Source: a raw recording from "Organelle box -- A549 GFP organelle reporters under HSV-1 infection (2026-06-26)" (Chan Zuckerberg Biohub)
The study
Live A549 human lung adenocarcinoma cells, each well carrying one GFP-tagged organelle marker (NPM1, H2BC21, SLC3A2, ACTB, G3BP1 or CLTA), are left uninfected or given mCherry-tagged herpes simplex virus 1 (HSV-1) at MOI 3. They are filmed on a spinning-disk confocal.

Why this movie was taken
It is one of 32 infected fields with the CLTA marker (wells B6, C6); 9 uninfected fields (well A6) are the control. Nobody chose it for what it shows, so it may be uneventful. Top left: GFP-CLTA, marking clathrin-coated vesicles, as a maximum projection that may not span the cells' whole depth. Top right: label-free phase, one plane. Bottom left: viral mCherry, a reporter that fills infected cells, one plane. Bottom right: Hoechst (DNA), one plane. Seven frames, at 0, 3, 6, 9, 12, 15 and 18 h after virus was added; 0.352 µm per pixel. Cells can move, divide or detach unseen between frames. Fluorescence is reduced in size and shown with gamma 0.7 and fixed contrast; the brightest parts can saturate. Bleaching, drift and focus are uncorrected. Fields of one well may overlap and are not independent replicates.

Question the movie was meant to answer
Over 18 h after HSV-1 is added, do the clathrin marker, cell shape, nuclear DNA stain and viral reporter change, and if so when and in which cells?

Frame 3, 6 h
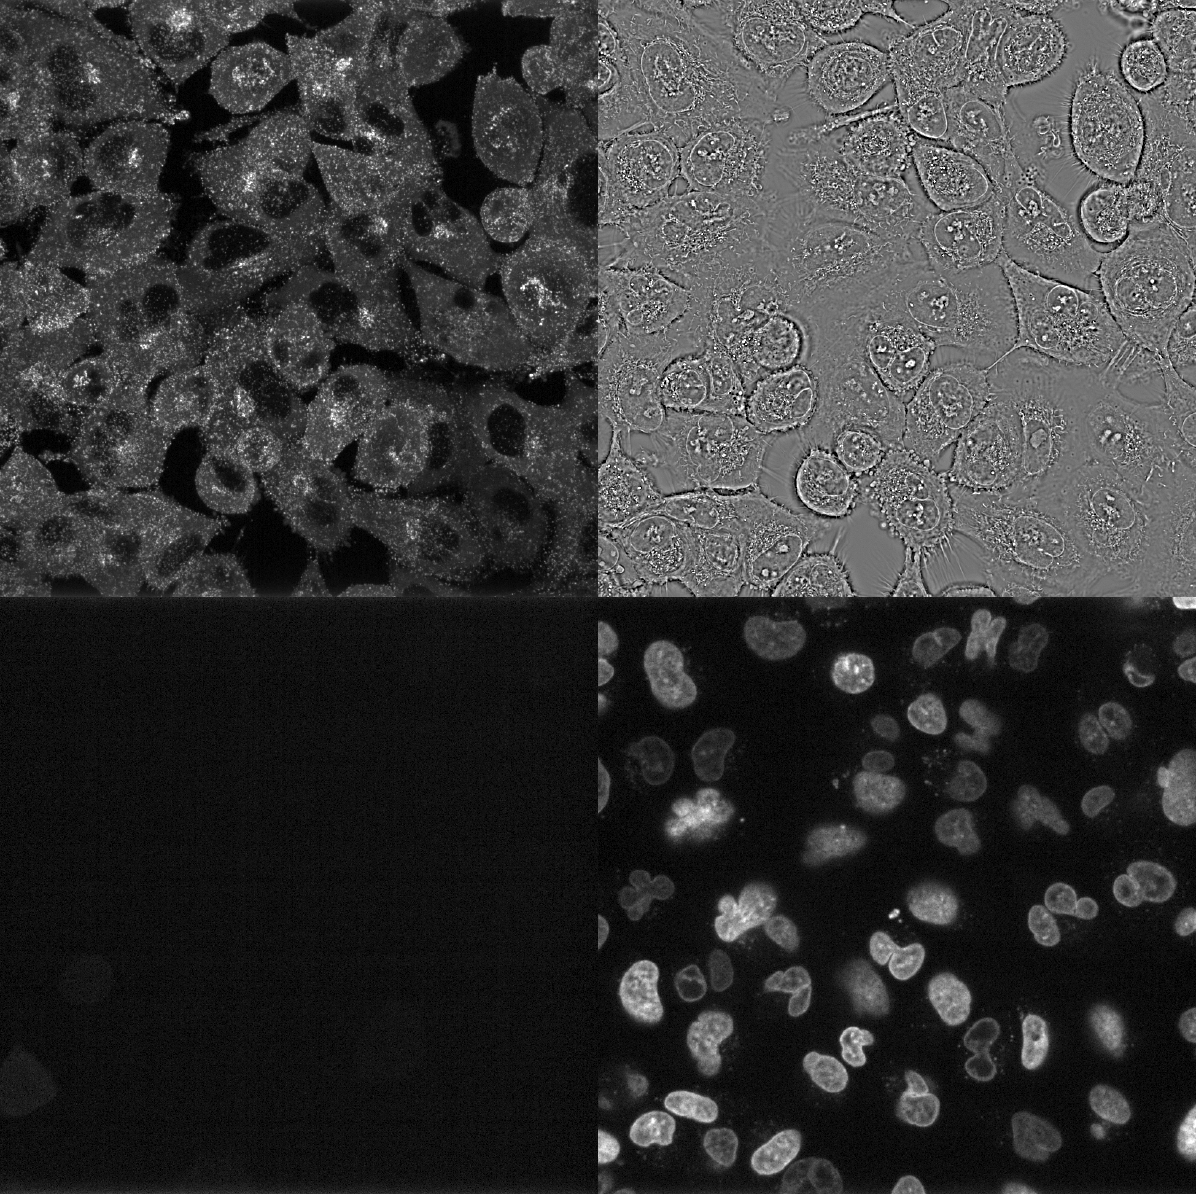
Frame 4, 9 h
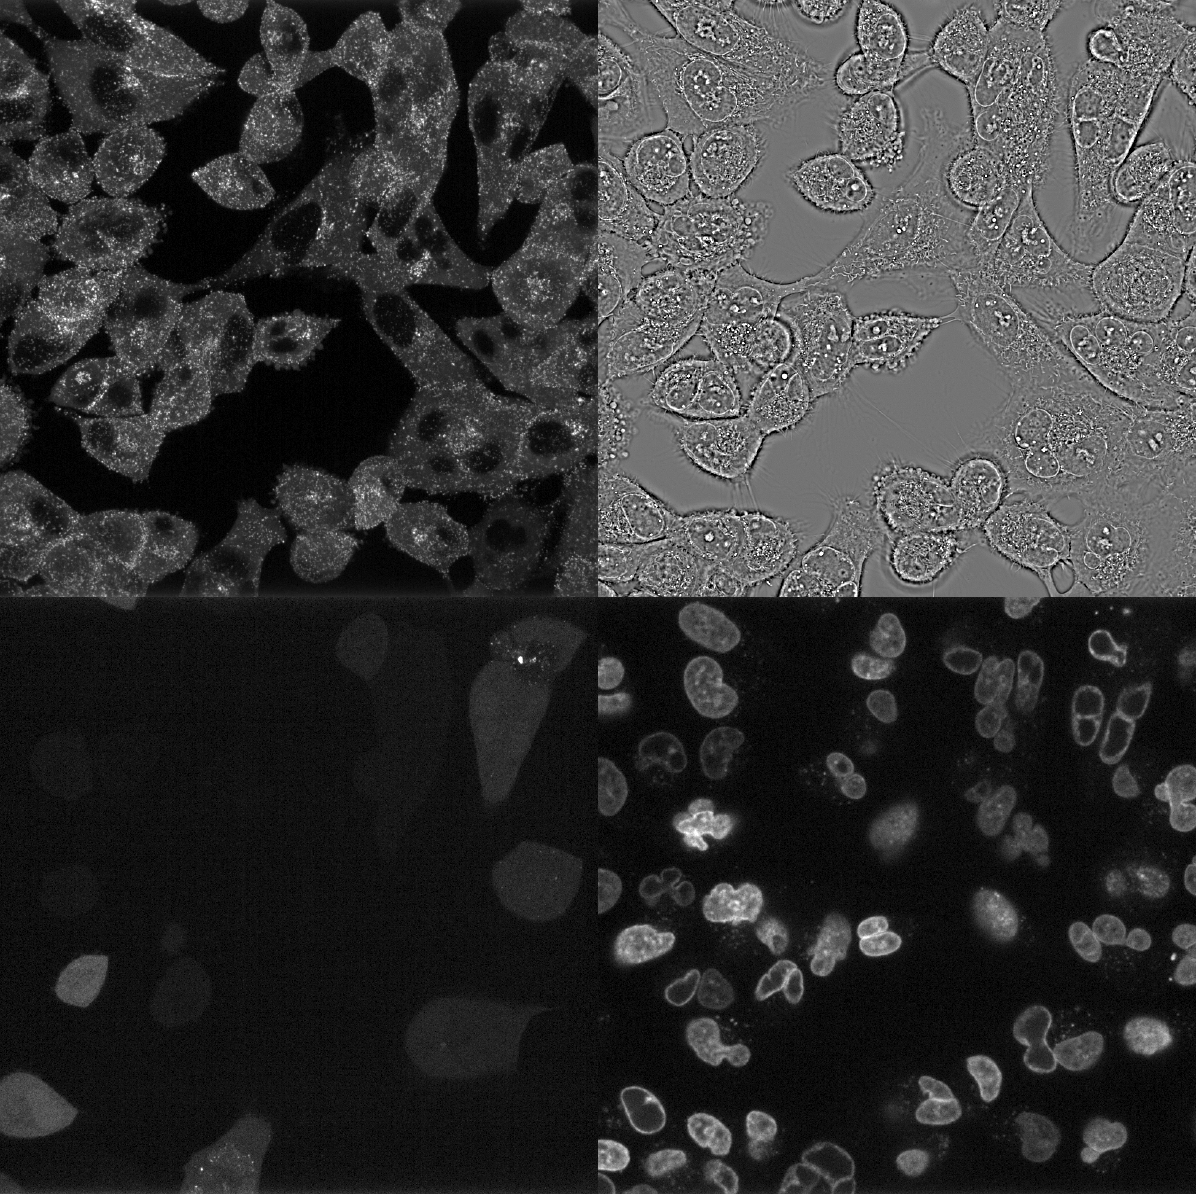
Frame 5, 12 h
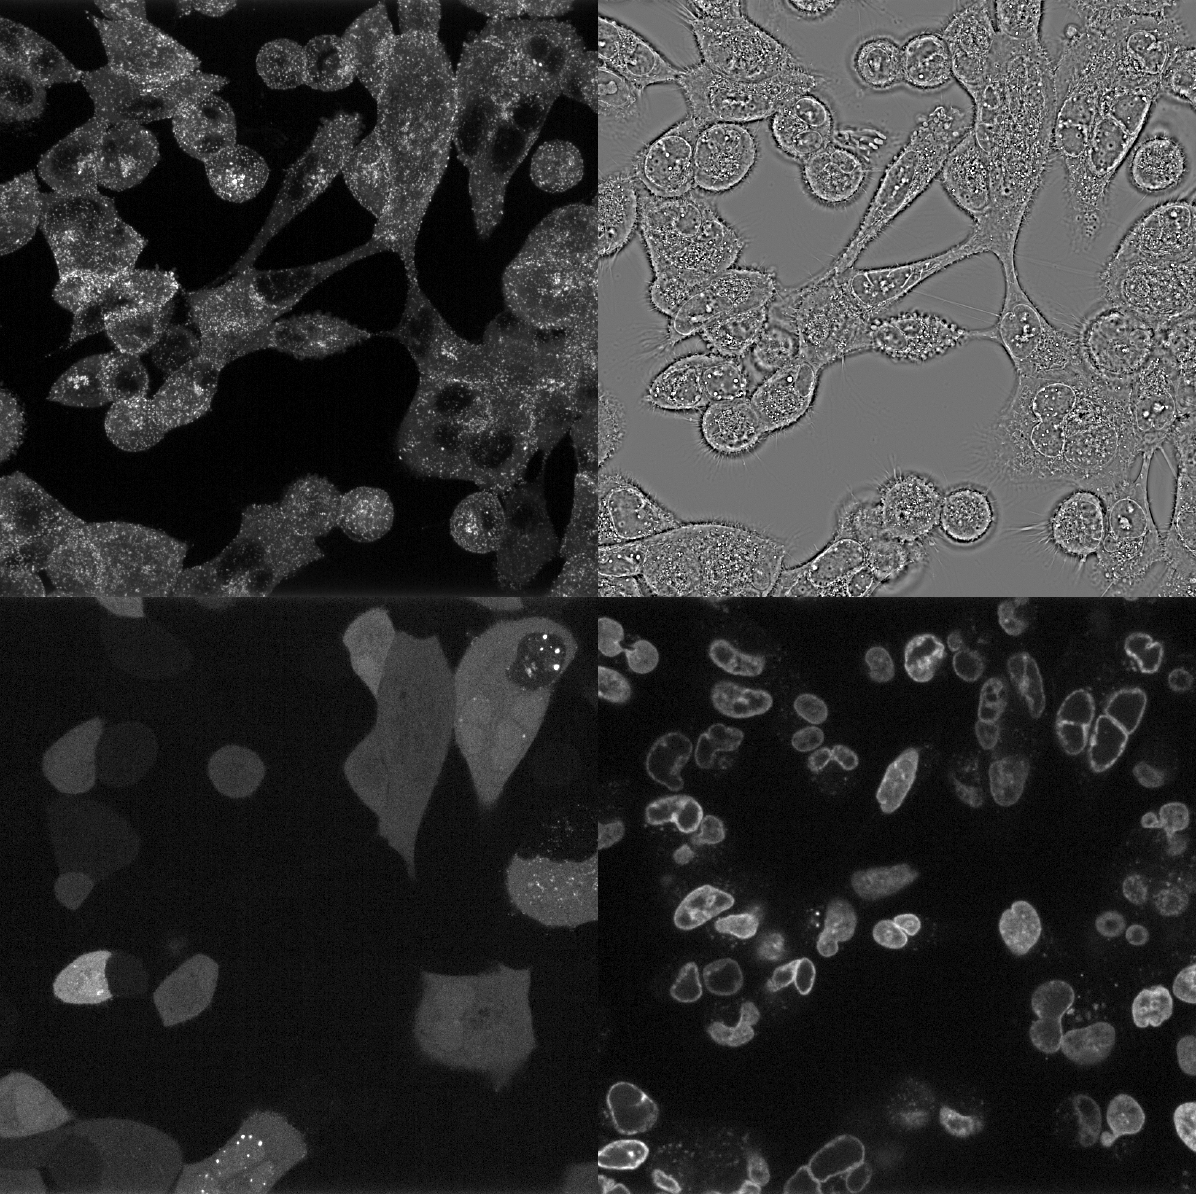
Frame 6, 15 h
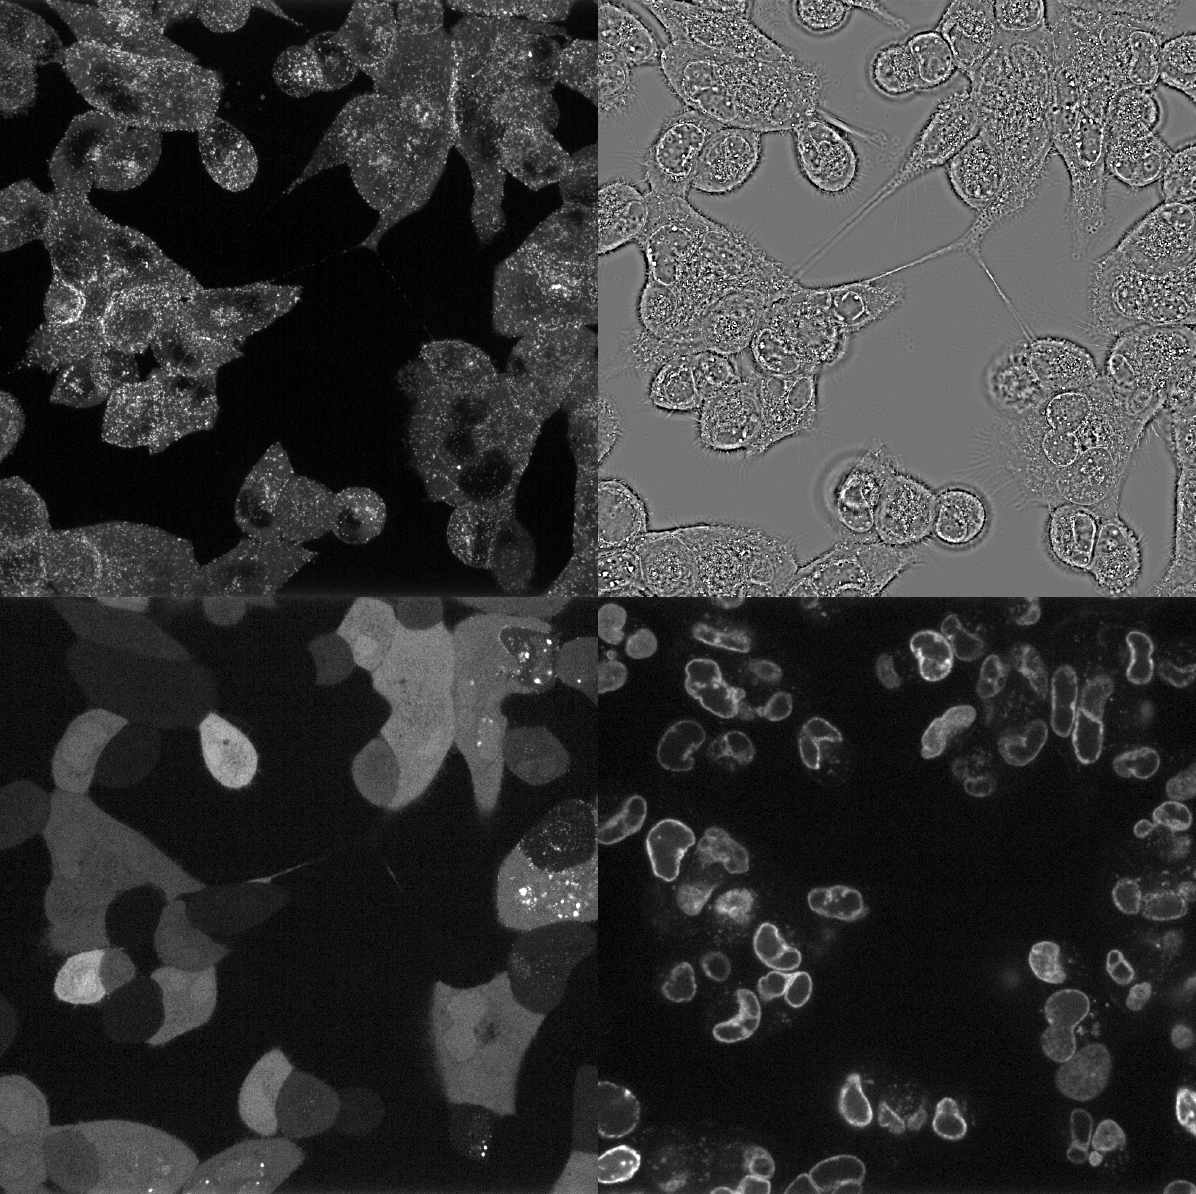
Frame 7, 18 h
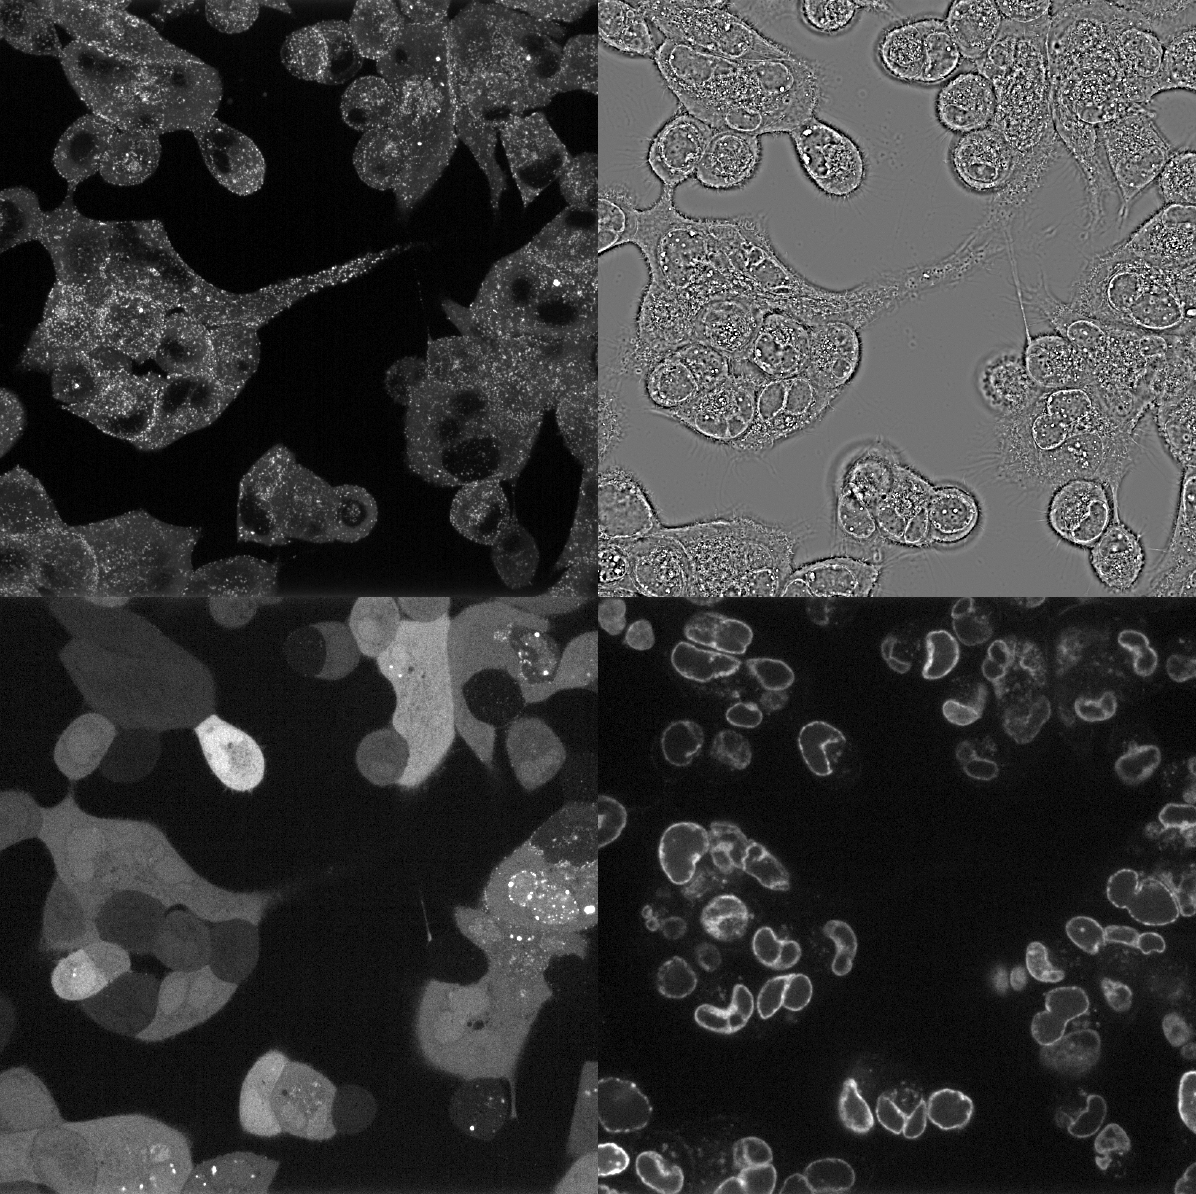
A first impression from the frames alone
Nuclei that seem to share one cytoplasm remodel at different times. Seen: the two-lobed nucleus is hollow and rim-stained while its companion stays filled at 9, 12 and 15 h, then dims and blurs at 18 h. Established: HSV-1 replicates in the nucleus, and viral replication compartments can displace host chromatin. Inference: viral genomes may have reached or become active in only one nucleus, making replication nucleus-autonomous even with shared cytoplasmic viral proteins. The large share of multinucleate A549 cells makes this a natural within-cell test. The main weakness is that shared cytoplasm is inferred from mCherry without a membrane label.

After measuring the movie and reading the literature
Late-joining nucleus lags after apparent virus-driven fusion
A herpes-infected cell with an already hollowed nucleus appears to fuse with a neighbour that showed no viral reporter, and the neighbour's nucleus stays filled with DNA for at least six more hours, although other nuclei that joined a similar fused cell hollowed quickly.

What is missing comes first: there is no membrane label, viral genome label or z-stack, and an attempt to measure how long filled reporter-positive nuclei normally persist lost most tracks. Fusion and the cause of any lag are therefore inferences.

The first reader saw a two-lobed nucleus turn hollow while a companion in seemingly the same cell stayed filled, and proposed virus working in one nucleus of a naturally multinucleate cell. The contrast is real in 1 of 1 cell and 3 of 3 frames. Rim-to-core Hoechst is 2.6-3.0 in the lobes at 9 h and 1.1 in the companion, which stays near 1.0 to 15 h; one lobe also reads low (1.15) at 15 h. Uninfected nuclei sit at 0.84-0.96. At 18 h the companion is blurred, not dimmer, and its state cannot be told.

Its history differs from the proposal. At 6 h the two-lobed nucleus is already hollow and faint mCherry fills only its own cell. The future companion lies beyond a sharp edge, at background (14.9 against 15.0; 17.7 inside). Every other nearby nucleus is negative too, so mistaken identity would not rescue a shared origin. By 9 h mCherry covers both nuclei without a border, its footprint has more than doubled, and unequal GFP-clathrin levels (145 and 56) have become intermediate (84-112). An infected cell fusing with its neighbour explains this best. Soft companion edges and a dip in one of two 15 h profiles keep an overlapping cell possible.

Field C_6_7 narrows the claim. A lone reporter-positive cell at 6 h becomes a large syncytium by 9 h. One nucleus, reporter-negative at 6 h, is inside and still filled at 9 and 12 h, mottled at 15 h. Two others that apparently joined are already partly hollow at 9 h (1.86). So 2 of 4 apparent recruits across two fields of one well lag, and 2 do not. Elsewhere a few reporter-positive nuclei also stay filled to 18 h, so slow remodelling is not special to recruits.

The proposed within-cell test is thus not clean: the nuclei differed before they shared cytoplasm. What survives is that at least six hours (9-15 h) in virus-marked cytoplasm did not visibly hollow the companion, although it enlarged. Later infection, late genome arrival, silencing, or a rim missed by one plane would all fit.

Chromatin pushed to the rim by HSV-1 is established (PMC6832731), and fusion of syncytial HSV-1 with uninfected neighbours is known (PMC5962101). The record is silent and does not name the strain. Unequal timing of nuclei after fusion is the only part I did not find in print, after a limited search.

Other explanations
1. Native binucleate cell with one uninfected nucleus (first reader's framing): for, no border from 9 h; against, mCherry border at 6 h and doubled footprint. Likelihood 0.06.
2. Separate cell above or below: for, companion edges are soft (rank 0.32, 0.16, 0.13 at 9, 12, 15 h) and one 15 h profile dips; against, no mCherry hole, one GFP outline. Likelihood 0.09.
3. Single-plane focus hiding a hollow companion: for, soft edges and no z-stack; against, rim/core near 1 in three frames with internal texture. Likelihood 0.1, compatible with fusion; it would remove the lag.
4. Neighbour infected independently and later, then fused: not excluded; it makes the lag simply a later infection.
5. Ordinary spread in nuclear timing, unrelated to recruitment: for, some reporter-positive nuclei stay filled (in B_6_6 one at 1.07, 0.99, 0.90, 0.99 from 9 to 18 h, in C_6_7 one at 0.91-1.29) and 2 of 4 recruits hollow fast. Not excluded.

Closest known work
PMC5962101 (opened passages), the nearest: cell fusion rarely occurs in HSV-1 infection, but syncytial variants fuse cells and a gB syncytial mutant 'prefers to drive fusion with adjacent uninfected cells'. Same: infected-to-uninfected fusion. Differs: Vero cells, endpoint counts, no nuclear staging in passages read. Left as new: live unequal timing of nuclei inside one fused cytoplasm.
PMC13556964 (opened passages): review, same fusion with uninfected neighbours; no nuclear timing in passages read.
PMC6832731 (opened passages): live HSV-1 compartment growth with Hoechst pushed to the rim, timing differing by cell type; no multinucleate comparison in passages read.
PMC7948757 (opened): between-cell asynchrony; search for syncytium terms returned nothing.
PMC5378911 (not opened; abstract): chromatin marginalisation.

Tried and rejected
Native binucleate origin (6 h mCherry border). Mistaken companion identity (all nearby nuclei mCherry-negative at 6 h). Saturation and repeated frames. Dimming at 18 h. A general lag of recruited nuclei (2 of 4 hollowed by 9 h). Automatic nearest-neighbour tracking to get a baseline persistence of filled reporter-positive nuclei lost most tracks, including the companion after 12 h, so no baseline rate is claimed. Automatic 18 h segmentation merged the nuclei and its sharpness pick was another nucleus; both discarded. B_6_1 origins untraceable; in lower-right C_6_7 unequal nuclei already share mCherry at 6 h, so fusion there, if any, predates the reporter.
Projection: Hoechst and mCherry are single planes, so no projection made the contrast, but one plane can miss a rim. Only GFP is a projection, and it carries only the single-outline and mixing arguments.

